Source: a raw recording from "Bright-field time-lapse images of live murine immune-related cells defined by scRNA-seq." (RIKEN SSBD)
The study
The depositors filmed single live mouse cells without labels, then isolated each with an automated cell picker and assigned its type by single-cell RNA sequencing. One set covers three cell lines (T cell, leukemia, hematopoietic progenitor); the other, which includes this movie, covers primary peripheral blood mononuclear cells (CD4+ T, CD8+ T and B cells).

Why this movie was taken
It is one recording of many in a collection pairing label-free movies with sequencing-defined cell types, and was not chosen for any event. It shows one primary B cell; any other cell in view would be of unknown type. No treatment, stimulus or control is recorded; medium, temperature and substrate are unknown. Imaging is greyscale bright field, one focal plane, Nikon Ti2-E inverted microscope, 20x objective. Brightness is optical contrast and depends on focus; there is no reporter. There are 30 frames, 1 min apart, 0 to 29 min. The single panel is a 32 x 32 µm crop, enlarged 4x (0.08 µm per pixel as shown), with fixed contrast and no averaging. The crop appears re-centred on the cell in each frame (inferred), so travel cannot be measured.

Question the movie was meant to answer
What do the shape, size, outline and internal texture of this B cell look like over 29 min, and do they change?

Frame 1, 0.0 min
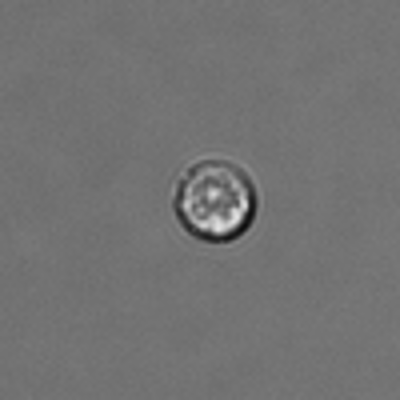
This is a single mouse B lymphocyte from blood, later identified by sequencing its RNA. A circulating B cell is mostly nucleus: patchy, condensed chromatin fills the centre, and a thin shell of cytoplasm carries a few mitochondria and vesicles. Beneath the plasma membrane, an actin cortex tied to the membrane by ERM proteins, with myosin II tension, keeps such a cell round. In other studies, antigen or chemokine loosens that cortex and makes B cells spread or polarise; here no stimulus is recorded, so the movie asks how steady an apparently undisturbed cell stays over half an hour.

The cell now looks intact and unpolarised. It is nearly circular and about 6.5–7 µm across, as expected for a small resting lymphocyte rather than an enlarged blast, and it shows no lamellipodium, trailing uropod or large bleb. Its sharp, refractile border suggests a rounded, weakly attached cell with its membrane intact, though bright field cannot prove viability. The mottled interior is probably chromatin clumps plus overlying organelles, but focus also shapes that texture. The outline is interrupted at one shoulder by a small notch, possibly a membrane fold or tiny protrusion; later frames should show whether it persists.

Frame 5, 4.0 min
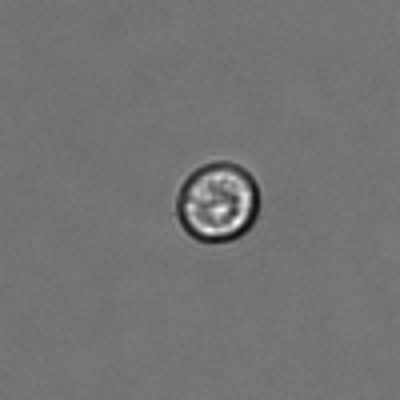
The B cell's cortex is active but has not committed to a front or rear. The shoulder notch is not visible at 1 min. At 2 min the cell bulges on that same side, with a ragged margin and a wider cytoplasmic crescent, while the rounded body, probably the nucleus, sits toward the opposite side. By 3 min the margin is smooth but slightly angular, and by 4 min the cell is a compact, faintly oval disc, about 7 by 6.6 µm. A likely cause is local actin-driven ruffling or a shallow bleb, pulled back by actomyosin tension; tilting of an uneven cell could contribute.

The internal pattern changes within minutes. Chromatin clumps rarely rearrange over micrometres that fast, so the nucleus or whole cell is more likely turning, with focus shifts adding to the change. The clumps at 0 and 1 min line up fairly well after a turn of about 55° in the image plane, which fits this, though most other steps do not line up so clearly. Size holds, but the surface fluctuates within minutes.

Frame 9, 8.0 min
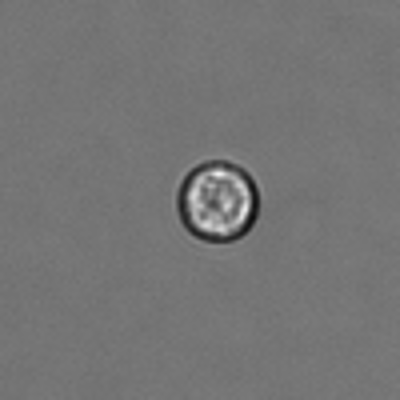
The B cell has settled into a smooth, nearly spherical form, as expected when cortical tension is balanced around the surface. The slight oval seen at 4 min rounds up, and through 8 min no bulge, ruffle or leading edge appears. Its diameter stays near 6.8 µm, so there is no sign of swelling, shrinkage or spreading.

The interior keeps changing even with the outline quiet, so this does not depend on surface protrusion. Turning of a loosely held cell or its nucleus is the likeliest cause: the chromatin-like clumps line up again after in-plane turns of roughly 25–30° from 4 to 5 min and, less firmly, 45° the other way from 7 to 8 min. By rough estimate, thermal motion alone could rotate a free sphere this size by tens of degrees per minute, so no motor activity is required. The steps from 5 to 7 min do not line up, so tipping out of the plane, organelle movement or focus drift is needed there. If the whole cell is turning, its steady round outline weakens the idea that the 2 min bulge was a fixed asymmetry tilted into view, and favours a brief protrusion that was retracted.

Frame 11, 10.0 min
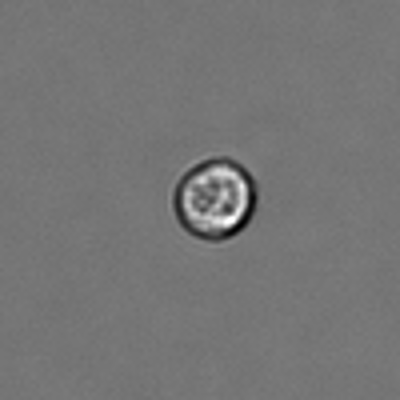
The B cell's smooth rounding was temporary: its surface is being mildly deformed again, still without a committed front or rear. At 9 min one side draws out into a shallow corner, and by 10 min the outline is gently angular, with a flattened stretch between two rounded shoulders. The cell remains about 6.5–7 µm across, so it is changing shape without obvious growth, shrinkage or spreading. Small local differences in actomyosin tension or membrane-to-cortex attachment could produce this within a minute, but a slightly uneven cell turning to show another side would look similar.

The dark, chromatin-like clumps again differ each minute. At 10 min they form a more compact group bordered by a wider clear zone on one side, suggesting that the nucleus sits off-centre and the cytoplasm is thicker there. Nuclear or whole-cell turning could expose that arrangement; focus may sharpen it. Nothing yet indicates directed polarisation.

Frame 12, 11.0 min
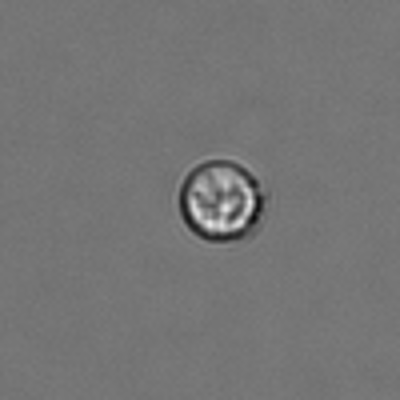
The B cell has rounded up again over most of its circumference, while one short stretch of its surface has become rough. The flattened side and shoulders seen at 10 min are gone, so that deformation relaxed or turned out of view within a minute. The margin is now broken into small dark segments with a notch between them and a faint nub outside. This suggests short ruffles, microvilli or a small membrane fold, probably built on local actin. A shed vesicle or a particle stuck to the membrane would look much the same. The cell body stays about 6.7–7 µm across, and the roughness has not grown into a lamellipodium or uropod.

The chromatin-like clumps now look more branched, but part of their layout carries over from 10 min without any turn. The cell probably rotated little during this minute, so the roughness is more likely to have formed in place than to have been carried round from elsewhere in the image plane; tipping from above or below remains possible.

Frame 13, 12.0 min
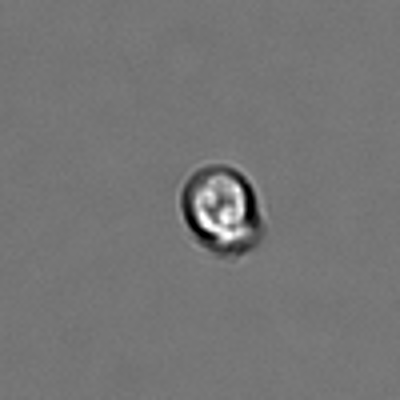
The B cell has broken its round symmetry, pushing out a broad, ragged protrusion at one end. Within a minute it lengthens to roughly 7.5–8 µm while narrowing to about 6 µm, so it is probably redistributing its contents rather than growing. The protrusion's faint, uneven margin suggests thin, ruffled membrane, and its site near the rough patch of 11 min makes an attached particle a less likely full explanation for that roughness.

Local actin assembly, with weaker cortical tension there and myosin squeezing elsewhere, could produce this shape. A smooth, pressure-driven bleb fits the ragged edge less well. The rounded central body, probably the nucleus, lies toward the opposite end, leaving a cytoplasm-rich pole. This is the clearest polarity so far, and turning of a rigid round cell cannot easily explain it, though turning may have brought the protrusion into profile. Front or rear remains undecided, because re-centring hides travel; focus may exaggerate the heavier rim.

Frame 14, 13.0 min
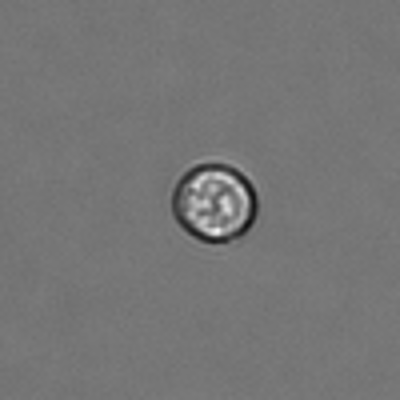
The B cell has lost its protrusion and rounded up within a minute, so the polarity at 12 min was not sustained in this view. It is again about 6.5–7 µm across, with a smooth border, one slightly flattened stretch, and a small step in the rim near where the ragged pole had been, possibly a remnant of the folded membrane.

Actin in the protrusion probably disassembled while cortical tension drew the membrane and cytoplasm back. Turning could instead have pointed the protrusion toward or away from the lens, but an unchanged elongated cell seen end-on should look about 6 µm wide. The slightly broader disc modestly favours real shape recovery, though focus blurs that difference.

The chromatin-like clumps now form a finer network filling most of the cell, and the clear cytoplasm-rich pole is gone. The nucleus may have recentred, or now overlies the thicker cytoplasm; the evener, thinner rim suggests that focus also changed.

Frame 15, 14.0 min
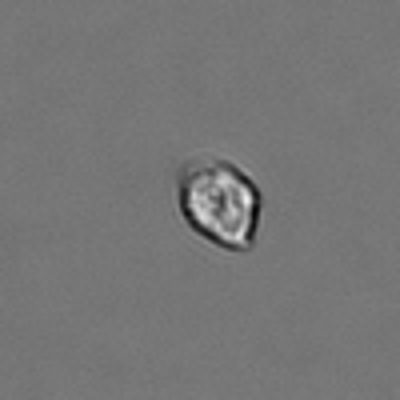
The B cell has polarised again within a minute, and now its two ends differ. One tapers to a blunt point close to the rim step seen at 13 min, while the other carries a broad, faint cap beyond a darker inner boundary. The cell stretches to about 8.5 µm including the cap and narrows to about 6.2 µm, so it is probably redistributing volume rather than growing.

The cap's smooth, low-contrast arc would fit a shallow bleb, with the inner line as cortex left behind, or a thin actin-filled lamella. The point resembles a contracted, uropod-like rear, and in other studies migrating lymphocytes show this front–rear layout. That assignment is a guess here, since re-centring hides travel.

The chromatin-like texture now runs roughly along the long axis, suggesting a nucleus squeezed or turned with the cell. The long axis points almost the same way as at 12 min. A cell this narrow seen end-on would show a disc about 6.2 µm across, smaller than at 13 min, so the cell probably did round up between the two elongations.

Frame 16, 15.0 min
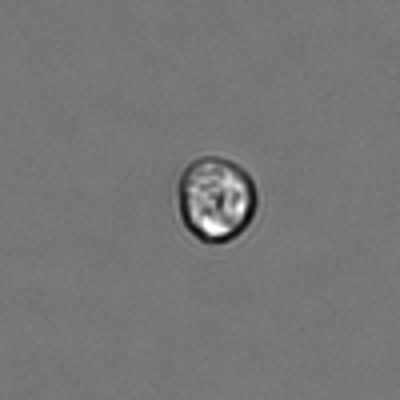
The B cell has drawn in its pointed end and regained a smooth, continuous border, leaving a slightly egg-shaped body about 7.2 by 6.5 µm. Actomyosin tension probably pulled the point back. At the opposite end the faint cap is replaced by a complete but thinner rim, with weak bands inside near the former inner boundary. The rim has been fainter toward this side in most frames, even round ones, so illumination or tilt explains part of that thinness. The change could be a bleb whose membrane regained a cortex as the old inner cortex broke down, or a lamella that folded back. Blebs in T cells with reduced Arp2/3 expand and retract within about a minute (PMC7028084), so one frame per minute cannot separate these.

A central dark bar and its neighbouring strand look similar to those at 14 min, so the cell probably did not turn far. This favours true shape recovery over an end-on view. A clear, bright crescent near the narrower end may be nucleus-poor cytoplasm, though focusing of light by the rounded cell could exaggerate it. The elongation was again short-lived.

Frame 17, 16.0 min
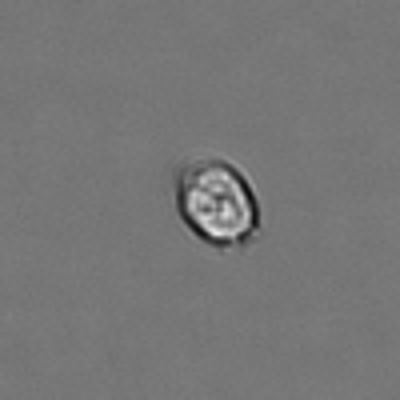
The B cell has polarised for the third time in five minutes, and again its two ends differ. It lengthens to about 8.2–8.8 µm, depending on how much of the faint cap is counted, while narrowing to about 6.1 µm, which fits redistribution of volume within a deformable cortex rather than growth. A faint cap reappears near the thin-rimmed end of 15 min, outside a dark, indented inner boundary. Membrane detaching from a locally weakened cortex or a new thin lamella could produce it; the indentation may instead be a fold.

The opposite end is blunt, its margin broken by notches and tiny nubs, probably ruffles, microvilli or short retraction fibres. It lies somewhat to one side of the former narrow end, close to the direction of the 14 min point. With two unlike ends back on nearly the same axis, an underlying polarity may outlast each brief elongation. The bright crescent has gone, but part of the chromatin-like layout carries over from 15 min, so the cell has probably not tumbled far. Front and rear remain unassigned.

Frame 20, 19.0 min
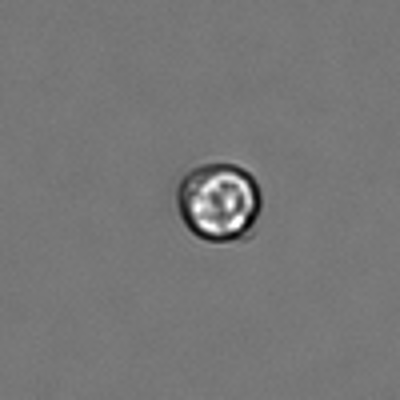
The B cell completes another round–elongate–round cycle while keeping nearly the same axis. It rounds to about 7.2 by 6.6 µm at 17 min, stretches to roughly 8.3 by 6 µm at 18 min, and is nearly circular again at 19 min. These proportions fit redistribution at near-constant volume. From 12 min it has alternated between longer and rounder forms every minute, and the long axes of the four elongated forms agree to within about 20°. Repeated actomyosin contraction and relaxation is a likely cause, but one frame per minute cannot give the true period.

At 18 min a faint-rimmed, granular pole again faces a notched end. Both leave traces in the round cell at 19 min: a granular, probably nucleus-poor pocket opposite a faint external nub. This favours real rounding over an end-on view and supports a lasting axis. Such stable orientation also argues against free tumbling during this bout. The cell may be loosely anchored, with nuclear movement, deformation and focus changing the chromatin-like pattern. Whether it migrates remains unknown.

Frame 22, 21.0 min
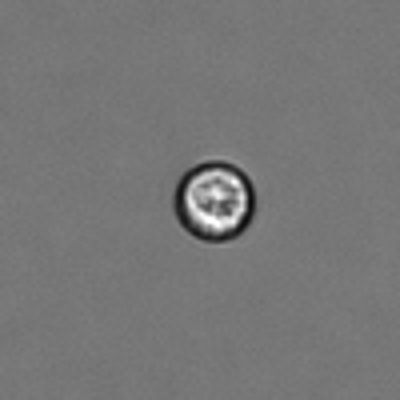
The B cell has stopped its large shape swings and settled into a rounded state, as expected if cortical tension has become more even around the surface. Had the minute-by-minute alternation continued, it should have elongated strongly at 20 min. Instead it is only faintly egg-shaped, roughly 7.2 by 6.5 µm along the old axis, and by 21 min it is a smooth disc about 6.8 µm across. The cycling was therefore either a limited bout or partly a product of sparse sampling.

The polar features fade in order. The external nub is gone at 20 min, while the granular pocket shrinks to a few streaks and is lost from that site by 21 min. Short streaks now lie inside the rim about a quarter turn away. The chromatin-like clumps also line up best after a turn of about 75° in the same direction, so the cell has probably rotated and carried the remnant pocket round. The orientation held through the elongations is then no longer fixed, which weakens the case for anchorage. The clumps sit within a fairly continuous clear ring, suggesting a more central nucleus, though focus contributes to that ring.

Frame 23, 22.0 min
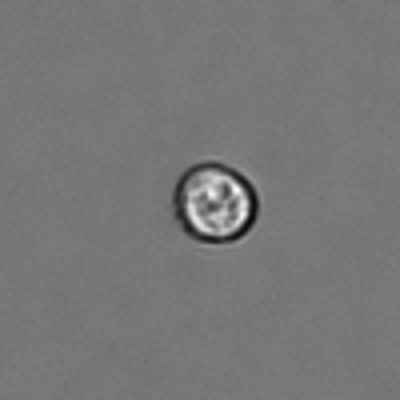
The B cell's rounded rest was brief: within a minute its cortex is uneven again, though the deformation is much milder than the 12–18 min elongations. One side flattens between two shoulders, leaving a body about 7 by 6–6.5 µm with no clear growth. Across from the flattening, the margin has become stepped and notched, probably with short ruffles, microvilli or a membrane fold. This rough stretch lies close to the streaks seen inside the rim at 21 min, so those may have been folds lying over or under the cell that have now come into profile; new local actin assembly could look the same.

Next to the roughness, a grey, low-texture pocket sits under a thinner rim, while separate chromatin-like clumps occupy the rest of the cell. The nucleus has probably moved off-centre or turned, leaving thicker cytoplasm there, with some help from focus. Smoothness at 21 min therefore did not mean that surface activity had ended, but one frame cannot show whether strong polarisation will return.

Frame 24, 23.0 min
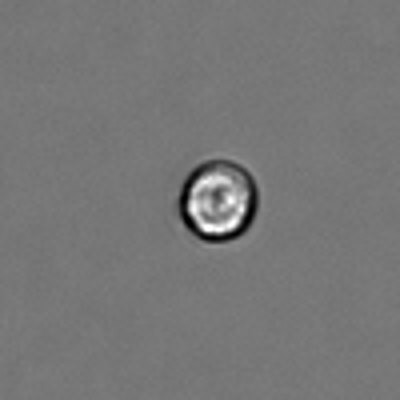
The B cell has smoothed its surface again: the notched, stepped margin of 22 min is gone, and the flattened side has filled out. Its body is now nearly round, about 6.9 by 6.6 µm, without clear growth or shrinkage. Only a slight straightening remains near where the membrane was rough, so short actin-based ruffles or folds there were probably drawn back flat against the cortex, though they could have turned above or below the focal plane.

The grey, low-texture pocket now lies under a thinner rim on the formerly flattened side, roughly a quarter turn from its earlier place. The chromatin-like clumps line up best after a turn of about 95° in that same direction, so the cell probably turned and carried the pocket with it. The rough margin should have travelled too, yet no roughness appears where it would have arrived, which fits its having been smoothed. Cytoplasm filling out the flattened side, as in a shallow bleb or when local tension relaxes, is an alternative, and the heavier rim and brighter inner ring suggest focus also changed.

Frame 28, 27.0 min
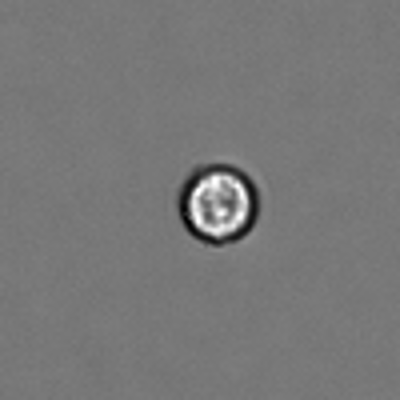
The B cell stays close to round, but keeps making small, short-lived surface deformations instead of returning to the strong elongations of 12–18 min. At 24 min it is mildly oval, about 7.2 by 6.7 µm, with a tiny notch in one margin. The nucleus-poor pocket has widened beneath the thin rim on the same side as at 23 min, and part of the chromatin-like layout holds its place, so the cell turned little in this minute. By 25 min the pocket is gone and the cell is rounder, while a faint, thin arc lies outside the opposite margin. This could be a small bleb or an actin-supported membrane flap. It is not visible at 26 min, but a tiny point occupies nearly the same stretch at 27 min, perhaps its folded remnant or a new microvillus-like protrusion.

Cortical tension probably confines these deformations, since the cell is again a disc about 6.8 µm across. Chromatin-like clumps scatter at 26 min, then gather within a clear ring at 27 min, suggesting a turning, more central nucleus, though focus contributes.

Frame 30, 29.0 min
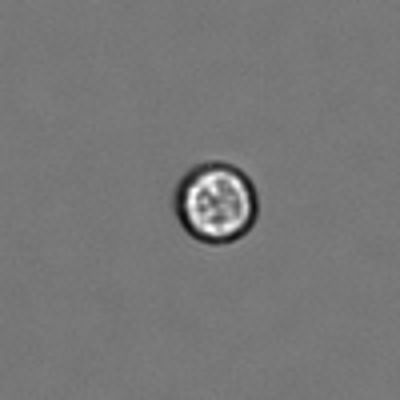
The B cell ends the recording rounded, its cortex once more holding the surface nearly smooth. The tiny point seen at 27 min is gone by 28 min, so it was probably a short fold or microvillus-like protrusion drawn back into the surface, though it could have turned out of focus. At 29 min only a slightly softer, thicker rim along one shoulder remains, too faint to call a new protrusion. The diameter is about 6.8–7 µm, the same as at the start within the uncertainty of the edge.

Chromatin-like clumps remain surrounded by a clear ring, consistent with a fairly central nucleus and a thin cytoplasmic shell. Their layout at 28 and 29 min is no more alike than in frames many minutes apart, so nothing shows that turning has stopped.

Over the half hour, the cell keeps its approximate size but not a fixed shape: a bout of reversible elongation at 12–18 min gives way to milder deformation. This suggests an active, elastic cortex without lasting polarity; what triggered or ended the bout is unknown, as is any migration.

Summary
A resting B cell is mostly nucleus, wrapped in a thin cytoplasmic shell. An actin cortex, attached to the membrane and tensed by myosin II, normally keeps it round; local actin growth, weaker attachment or uneven contraction can deform it. In other work, active ERM proteins sit at the membrane of resting lymphocytes, and chemoattractants break cell symmetry by transiently dephosphorylating them (PMC7073024). None of these molecules is visible here.

This cell began nearly circular, about 6.8 µm across, with a small shoulder notch. It bulged raggedly at 2 min, was smooth and round by 8 min, became slightly angular at 9–10 min and roughened on one side at 11 min. At 12, 14, 16 and 18 min it lengthened to about 7.8–8.7 µm, faint caps included, and narrowed to about 6.1 µm, rounding wholly or partly in between (13, 15, 17 and 19 min). Redistribution of roughly constant volume explains this better than growth. Milder deformations followed, and it ended as a disc of about 6.8–7 µm. The cortex therefore probably stayed active and elastic, without lasting polarity. The trigger is unknown, and re-centring hides any migration.

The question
The movie answers this partly. The B cell is small and usually round, with a sharp border and a mottled, chromatin-like interior inside a clearer ring (0, 21 and 29 min). Its rounded diameter stays near 6.8 µm, so there is no evident net growth, although true volume cannot be measured in one plane. Its shape and outline clearly change: the margin roughens at 11 min, the cell elongates at 12, 14, 16 and 18 min, and it is still egg-shaped at 15 min. Internal texture also changes, partly because the cell or its nucleus turns; nuclear and whole-cell turning, organelle movement and focus cannot be fully separated, and the rim darkens slowly through the recording as if focus drifted. B cells in this collection vary: of three others compared, one stayed round throughout, with length never more than about 1.1 times width, while two deformed repeatedly and more strongly. A few cells cannot show which behaviour is typical.

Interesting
First, strong elongation clustered at 12–18 min. This could be a bout of cortical contractility or an abortive attempt to polarise. I am fairly sure of the shape changes but unsure of the mechanism and rhythm. Imaging every few seconds with labelled actin and myosin, with and without myosin II inhibition, would test it, alongside unlabelled cells to check for light effects.

Second, unlike ends recurred: a faint cap or granular pole opposite a pointed or notched one (14, 16 and 18 min), with the long axes at 12–18 min agreeing to within about 20°. A polarity axis may have outlasted each elongation. Confidence is low to moderate: the rim is fainter toward one side in most frames, even round ones, and in some other B cells of the collection too, so a thin rim alone is weak evidence of a pole. Labelled ERM proteins and membrane, filmed in 3D without re-centring, could separate bleb, lamella and uropod and reveal travel.

Third, the chromatin-like pattern loses most of its likeness within a few minutes, even under a smooth outline. In some steps it lines up again after a turn in the image plane (about 55° from 0 to 1 min, 75° from 20 to 21 min and 95° from 22 to 23 min), and in the last two the nucleus-poor pocket or its streaks move the same way. The nucleus or whole cell probably rotates at times, by amounts that passive tumbling could produce; confidence is moderate for those steps and low elsewhere, because most steps show no clear turn and focus also varies. Live DNA and surface markers in rapid z-stacks, with fixed cells as a control for passive tumbling, would distinguish these.

